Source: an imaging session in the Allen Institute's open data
# Answering a picture after it has gone: upper visual cortex in a mouse that stopped working

In this patch of mouse primary visual cortex, the largest responses to a familiar picture began after the picture had vanished. Only a tenth of the excitatory cells responded strongly, and more than half of those were active in the blank gap between flashes. Over the whole hour, the pictures added almost nothing to the total activity of the cells. That constant total hid opposing effects. A repeated picture excited the tissue when the mouse ran and, as the hour went on, came to suppress it when the mouse stood still.

These effects were unusually easy to separate because the mouse gave up its task after about seven minutes. It later alternated between standing and short sprints while the pictures kept coming, with almost no licking or reward to confuse matters. All measurements below come from one session in one animal.

## The circuit and the experiment

Excitatory cells in layer 2/3 of primary visual cortex combine input from layer 4 with local excitation, inhibition and feedback, and send the result to higher visual areas. Here 374 of them were imaged 175 µm below the surface, 31 times a second, in a male mouse aged 199 days. They carried the slow calcium indicator GCaMP6s, which also filled the neuropil, the mesh of excitatory axons and dendrites between the cell bodies. The neuropil gives a pooled measure of local input and output.

Responses are given as percent changes in fluorescence. For cell bodies, neuropil light is subtracted from the change but not from the baseline, so the percentages are conservative. A "calcium event" is a detectable jump in a cell's signal. It probably marks a burst, since this kind of imaging misses most single spikes (Huang et al., 2021, eLife).

The mouse had met the same eight natural pictures in 60 earlier sessions. One picture flashed for 250 ms every 750 ms, with gray between, and after typically a dozen flashes another took over. Licking after a change earned water. About 4% of flashes were omitted. Five minutes of gray screen came before and after the hour of flashes, and ten showings of a 30-second movie ended the session.

The mouse caught 9 of its first 12 test changes, but may have been guessing: in the first seven minutes it also licked prematurely on 84 trials and answered all four sham changes. It caught only 2 of the remaining 313 real changes. It was not drowsy. Its pupil widened by about a third over the hour, and in the last 43 minutes it made 320 dashes, typically lasting 2.6 s and reaching 42 cm/s.

## 1. Most of the strong responses follow the picture's disappearance

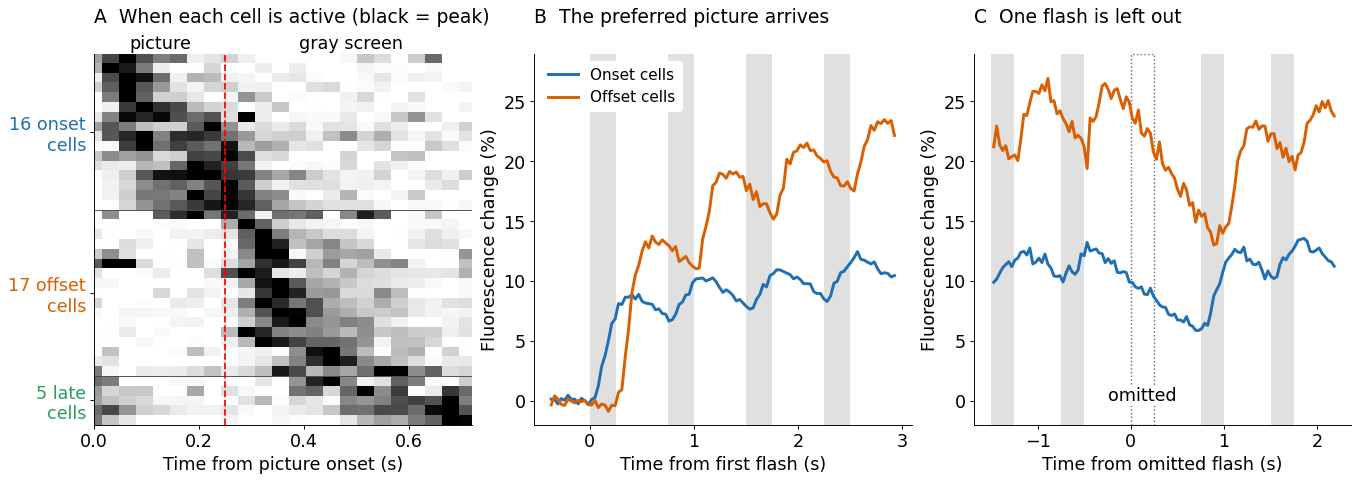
Thirty-eight cells (10%) responded strongly, meaning that repeats of their best picture raised their fluorescence at least 5% above the level for a typical picture. The median was 13% and the largest 89%. In 31 of these cells the second-best picture did less than half as well. Each picture had between one and seven such cells.

Their activity tiled the flash cycle (panel A). Sixteen **onset cells** were active while the picture was on. Seventeen **offset cells** became active once it had gone, with activity peaking about 70 ms after its disappearance. Five **late cells** were most active in the second half of the gap. Of the 38, 37 fell in the same group in two separate halves of the trials. The groups were intermingled in the tissue.

Offset cells made up seven of the ten strongest responders and supplied 59% of the summed response of the 38, against 30% from onset cells. Without the two largest responders the shares were 47% and 38%, and the lead was confined to the strong end of the population. With the threshold lowered to 2%, onset cells numbered 49, offset cells 35 and late cells 13.

The first flash of a preferred picture shows the difference most plainly (panel B, where shading marks the flashes). Onset cells reached half of their response 160 ms after the picture appeared. Offset cells stayed flat throughout the picture, then rose sharply and reached half at 380 ms. The staircase over later flashes reflects calcium signal piling up, because it decays with a time constant of about 1.5 s.

Offset cells were not keeping time with a learned rhythm. When their flash was omitted, their response was absent too (panel C). Eye and body movements did not explain them either: 16 of the 17 kept their timing when the mouse was still and its gaze steady.

Fluorescence during the gap identified the repeating picture on 98% of held-out flashes, where chance is 12.5%. Even the 336 weakly responding cells together gave 90%. Lingering calcium is enough to explain this, since the full readout was 97% correct when the flash was omitted. Offset cells did add new information, however. The fresh signal arising in each gap identified the picture on 67% of flashes in offset cells, against 35% in onset cells.

Earlier work on this task noted that excitatory cells sometimes respond after picture offset (Garrett et al., 2020, eLife). Here such responses included the very largest. The simplest explanation is that removing a picture is itself a stimulus: bright patches darken and dark patches brighten, so a cell tuned to the picture's negative receives its ideal input at that moment. Rebound from picture-specific inhibition would look similar. Flash duration never varied, so a long fixed delay from onset is not strictly excluded.

## 2. A repeated picture excites the tissue during running and suppresses it at rest

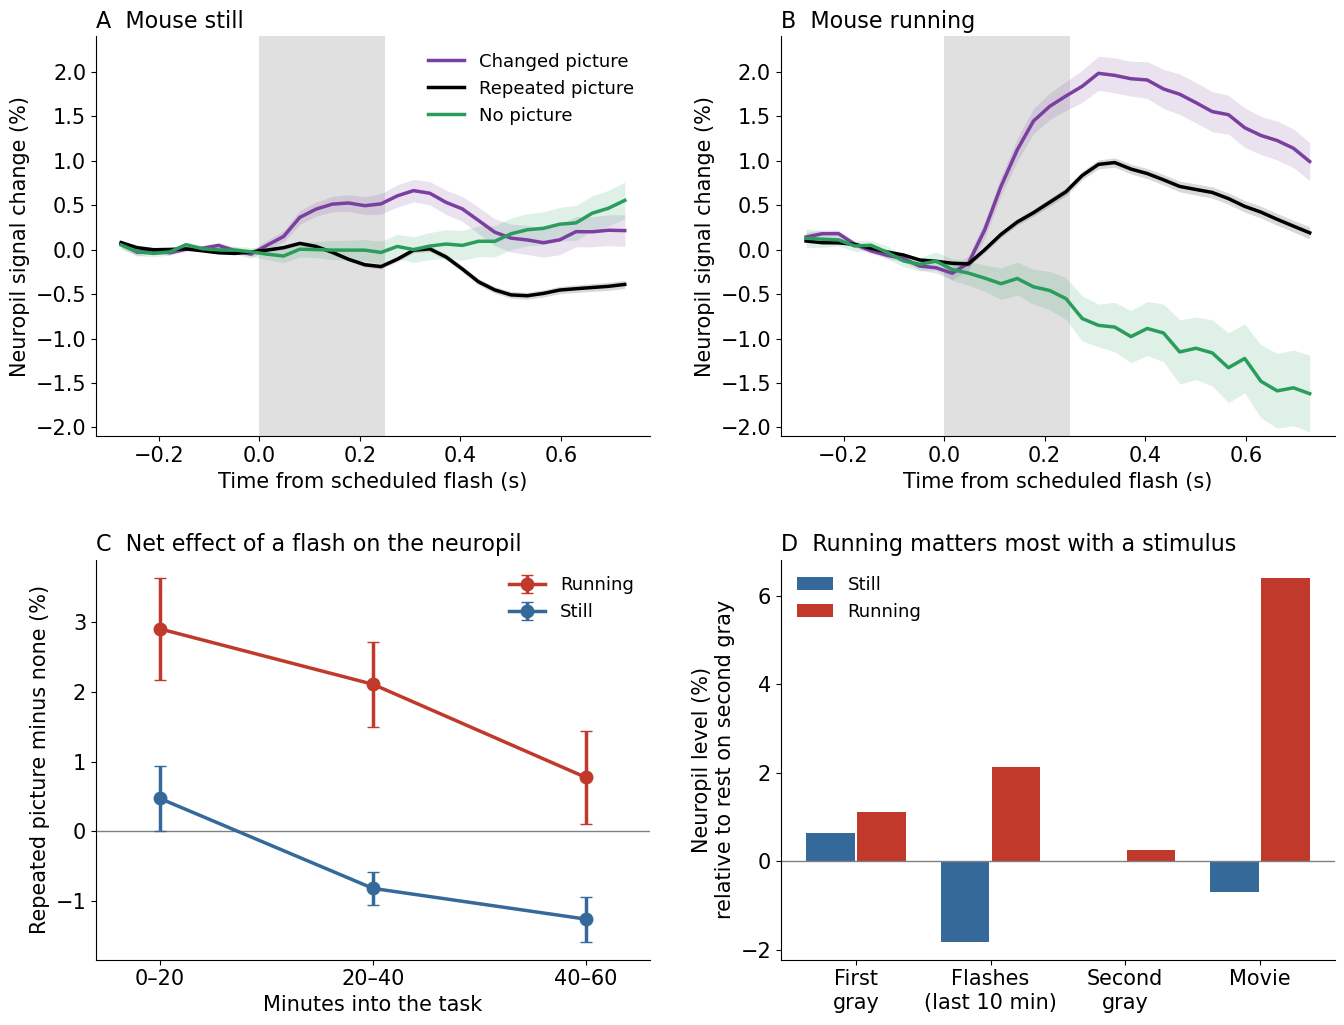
Omitted flashes reveal what the circuit would have done without a picture. Against that reference, a repeated picture had opposite effects in the two behavioural states (panels A and B; bands and bars are standard errors). During running it left the neuropil 1.8% brighter, half a second or so after onset. At rest it left the neuropil 0.7% dimmer. Both effects were beyond chance (p < 0.001, from 31 and 94 omissions), and both survived allowance for picture identity, pupil size and brain movement.

Fluorescence in the 336 weakly responding cell bodies followed the neuropil, but too faintly to tell from leftover neuropil light. Their calcium events confirmed the suppression at rest, summing to about 40% as much after a flash as after an omission, with ten cells supplying half of the difference. Their summed events showed no excitation during running.

The strong responders were excited in both states, but running multiplied their response to each flash by a median of 1.9. It significantly enhanced 23 of the 38 and weakened two. About four-fifths of the enhancement remained after allowing for gaze, brain movement and time.

Running did much less without a picture (panel D). It raised the neuropil by 3.9% during the last ten minutes of flashes, but by only 0.25% on the gray screen immediately afterwards, despite a brief 1.2% rise as dashes began. This argues against a simple artefact of movement or blood flow. Cell bodies agreed: running raised their event rate from 0.61 to 1.32 per minute during those flashes, but only from 0.81 to 0.85 on the gray screen. On the opening gray screen, however, their rate doubled during its 24 s of running. In other work, too, a gray screen allowed nearly the full effect of running on excitatory cells, and only darkness largely removed it (Pakan et al., 2016, eLife).

The change of sign belongs to the pooled signal and need not occur in any one cell. The most clearly suppressed cells (section 4) stayed suppressed in both states: flashes cut their event rate from 4.1 to 1.3 per minute at rest and from 5.3 to 2.4 during running. Each flash probably recruits both excitation and inhibition, and running amplifies the excitation until it wins. No inhibitory cells were recorded, so this is an inference.

## 3. Suppression builds over the hour while the picture code holds

The suppression at rest was not there from the start (panel C above). In successive 20-minute periods, the net effect of a flash on the resting neuropil was +0.5% (indistinguishable from zero), −0.8% and −1.3%. During running it fell in parallel, from +2.9% to +2.1% to +0.8%, although those values rest on only 8 to 12 omissions each. Running and elapsed time thus seemed to act as separate, opposing influences on the same balance. In the last half hour, seven of the eight pictures held the resting neuropil 1 to 4% below its level on the final gray screen.

The strong responders did not fade. Their summed response was 13% larger in the last 20 minutes than in the first. A readout of picture identity learned from the first 20 minutes was still 97% correct in the last 20. After the mouse had quit, the first flash of a new picture was enough to identify it 84% of the time, so this cortex still distinguished the pictures.

Individual cells were less steady than the group. Four of the 38 strengthened significantly and seven weakened. These shifts partly tracked changes in the cells' resting brightness, so some may reflect a slow drift of focus.

One guess is that inhibition evoked by the pictures strengthens with exposure, even after 60 sessions. Somatostatin-expressing inhibitory cells in layer 4 respond more to a stimulus as it becomes familiar over days (Hayden et al., 2021, Journal of Neuroscience), and something similar might operate within an hour. Alternatively, background activity may rebound more strongly in the gaps. Indeed, the resting neuropil fell 0.8% during an omission in the first period and rose 0.9% in the last, while its course after a flash changed far less. Time, pupil size and loss of interest in the task changed together, and this session cannot say which was the cause.

## 4. Cells that respond to an omission are mostly cells that prefer gray

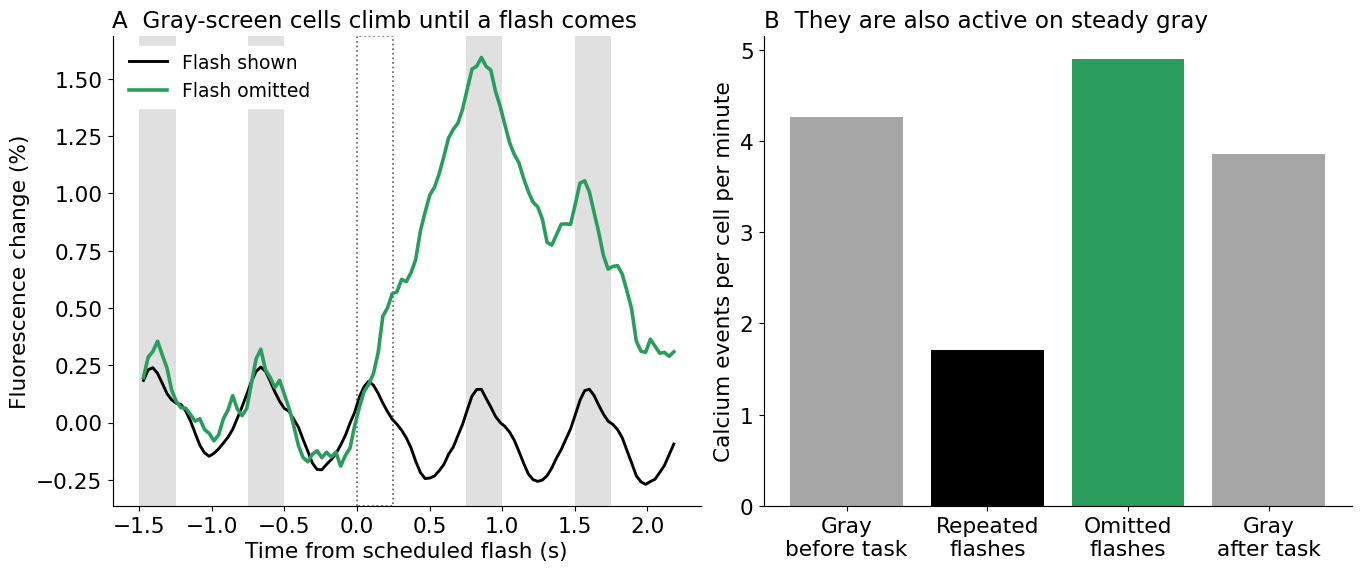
Another set of cells, by coincidence also 38, became more active when a flash was omitted. Only three were among the strong picture responders, and all three were late cells. The average rise was small, about 1.3% on held-out omissions.

Such cells might seem to signal a violated expectation, but their timing suggests something simpler. As a group they began to climb in ordinary gaps, roughly 200 ms before the next flash was due, and each flash turned the climb around (panel A). When no flash came they kept climbing, until the next real picture cut them off.

They were also active when there was no flash to expect (panel B). They produced 1.7 events per minute during repeated flashes and 4.9 during omissions. On steady gray they produced 4.3 before the task and 3.9 after it. Across all cells, those that gained most from an omission tended to gain most from the final gray screen (rank correlation 0.57).

The match was imperfect. Four very active cells supplied 70% of the group's events on the final gray screen. Without them its rate was 1.2 per minute, above its 0.7 during flashes but well below its 2.8 during omissions. A brief rebound, or some effect of expectation, may add to their plain preference for gray.

These cells probably have a standing drive that each picture interrupts through inhibition. Electrical recordings in the same task likewise found that visual cortical firing ramps through an omission with no distinct response at the expected time, and that omission activity grows over the session (Nitzan and Buzsáki, 2025, Science Advances). VIP-expressing inhibitory cells, which can release excitatory cells from inhibition, ramp in the same way between familiar pictures (Garrett et al., 2020). They are a candidate source of the climb.

## 5. The circuit marks changes that the mouse ignores

A changed picture raised the neuropil by 1.5% just after the flash, against 0.4% for a repeat. The difference persisted after the mouse had quit (1.3% against 0.4%). It was also present in both states: 2.1% against 1.0% in running, and 0.6% against zero at rest.

Onset and offset cells both adapted, and to a similar degree. Their first response to a preferred picture was about 1.5 times their response to later repeats, or 1.3 to 1.8 times depending on the allowance made for indicator decay, although the coarser calcium events did not show this. The extra response was gone by the second flash in onset cells and by the third in offset cells. After that they kept responding without further loss through at least ten flashes. Late cells showed no such boost.

About 25 weaker cells responded mainly on the first flash, with 2.4% against roughly 1% on later ones in held-out trials. Each did so for its own picture and barely responded to changes to the others. The pooled change signal therefore appears to be built from picture-specific responses that have not yet adapted.

The circuit kept some trace of its recent history. One omitted flash was enough to enlarge the next response of onset and offset cells by a median of 27%. The returning picture raised the neuropil by 1.2%, nearly as much as a change. A longer run of the old picture also enlarged the neuropil's response to the new one, by 0.5 ± 0.2 percentage points for each doubling of the run. In contrast, it made no clear difference whether the new picture had last been seen ten seconds or three minutes earlier.

Fast adaptation with recovery over seconds fits short-term depression of synapses, which has been proposed as the memory that mice use in this task (Hu et al., 2021, PLoS Computational Biology). Depression of the old picture's inputs would not by itself enlarge the response to a different picture. The effect of run length hints at a slower process, perhaps a waning of shared inhibition.

The 17 changes in the first six minutes evoked a much larger neuropil response, 3.9%. This could be an effect of engagement, but licking, reward and the freshness of the session all coincided with it.

## 6. A movie recruits cells that the pictures left quiet

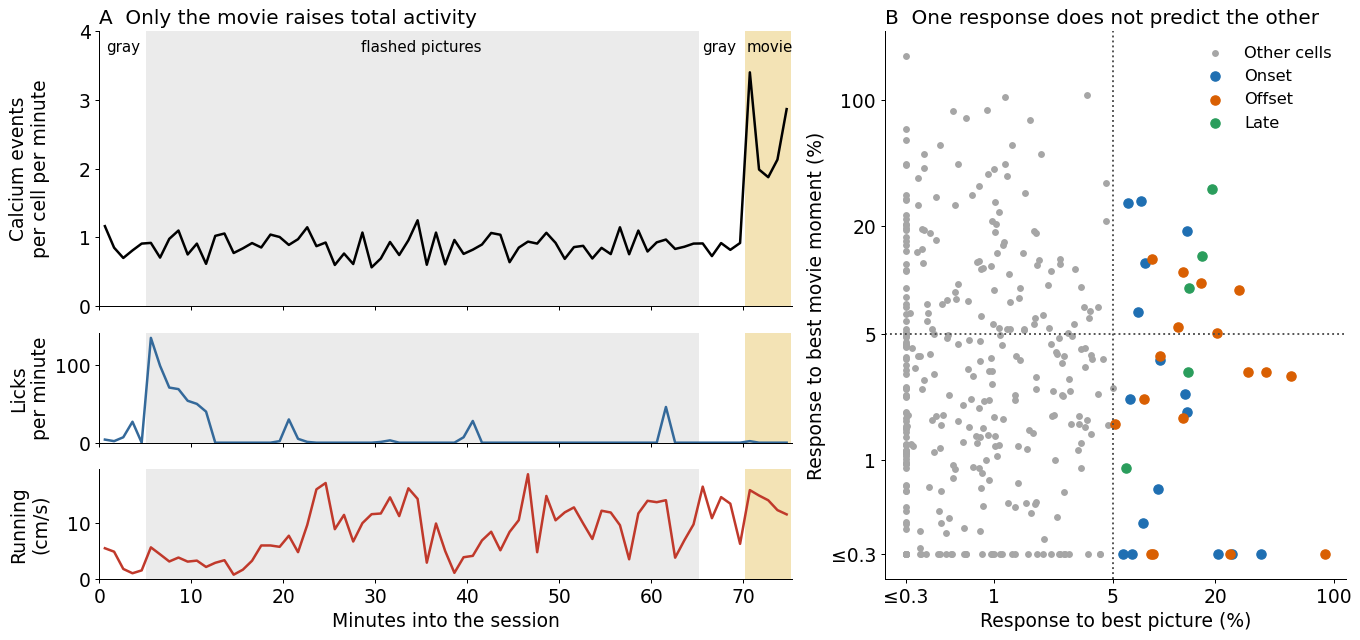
Averaged over cells and behavioural states, activity was almost the same with and without pictures (panel A). Cells produced 0.85 events per minute on the first gray screen, 0.88 during the flashes and 0.84 on the second gray screen. The flashes changed which cells were active, and when, while leaving the total alone.

The tissue could do much more. The movie raised the rate to 2.45 events per minute, with 4.9 on the first showing and 2.2 on the other nine. The mouse ran more during the movie, often at the same scenes, but the increase held within each state: the rate was 1.9 times the task rate at rest and 2.8 times during running.

Some moment of the movie drove 133 cells (36%) past the 5% threshold, and 119 of these had not responded strongly to any picture. Their quietness in the task therefore cannot be blamed on poor health or a failing indicator. Part of the movie's advantage came from offering more scenes. Counting only fresh rises in fluorescence, eight evenly spaced moments recruited about 43 cells, against 23 for the first flashes of the eight pictures.

A cell's response to the pictures said nothing about its response to the movie (panel B; rank correlation −0.01). Fourteen of the 38 strong picture cells also responded strongly to the movie, just the number expected by chance. The cells that dominated the task therefore seem to have been the ones whose tuning matched those pictures, rather than a generally excitable class.

Familiar pictures are known to recruit fewer excitatory cells than novel ones (Garrett et al., 2020), and long training may have thinned the response here. The movie also differed in having motion and no gaps, so familiarity is only one candidate.

## What the session suggests

This circuit represented well-known pictures most strongly in a few selective cells, many of which responded as the picture left. Those cells kept reporting for an hour whether or not the mouse used the information. Around them, the pooled activity of the tissue was more changeable: raised by running and by a change of picture, increasingly suppressed by the flashes at rest, and released by gray. A plausible reading is that stable, selective excitation decides which cells respond, while adjustable inhibition decides how quiet the rest are. Recording inhibitory cells alongside them, and varying the length of the flash, would test both that idea and the origin of the offset responses.

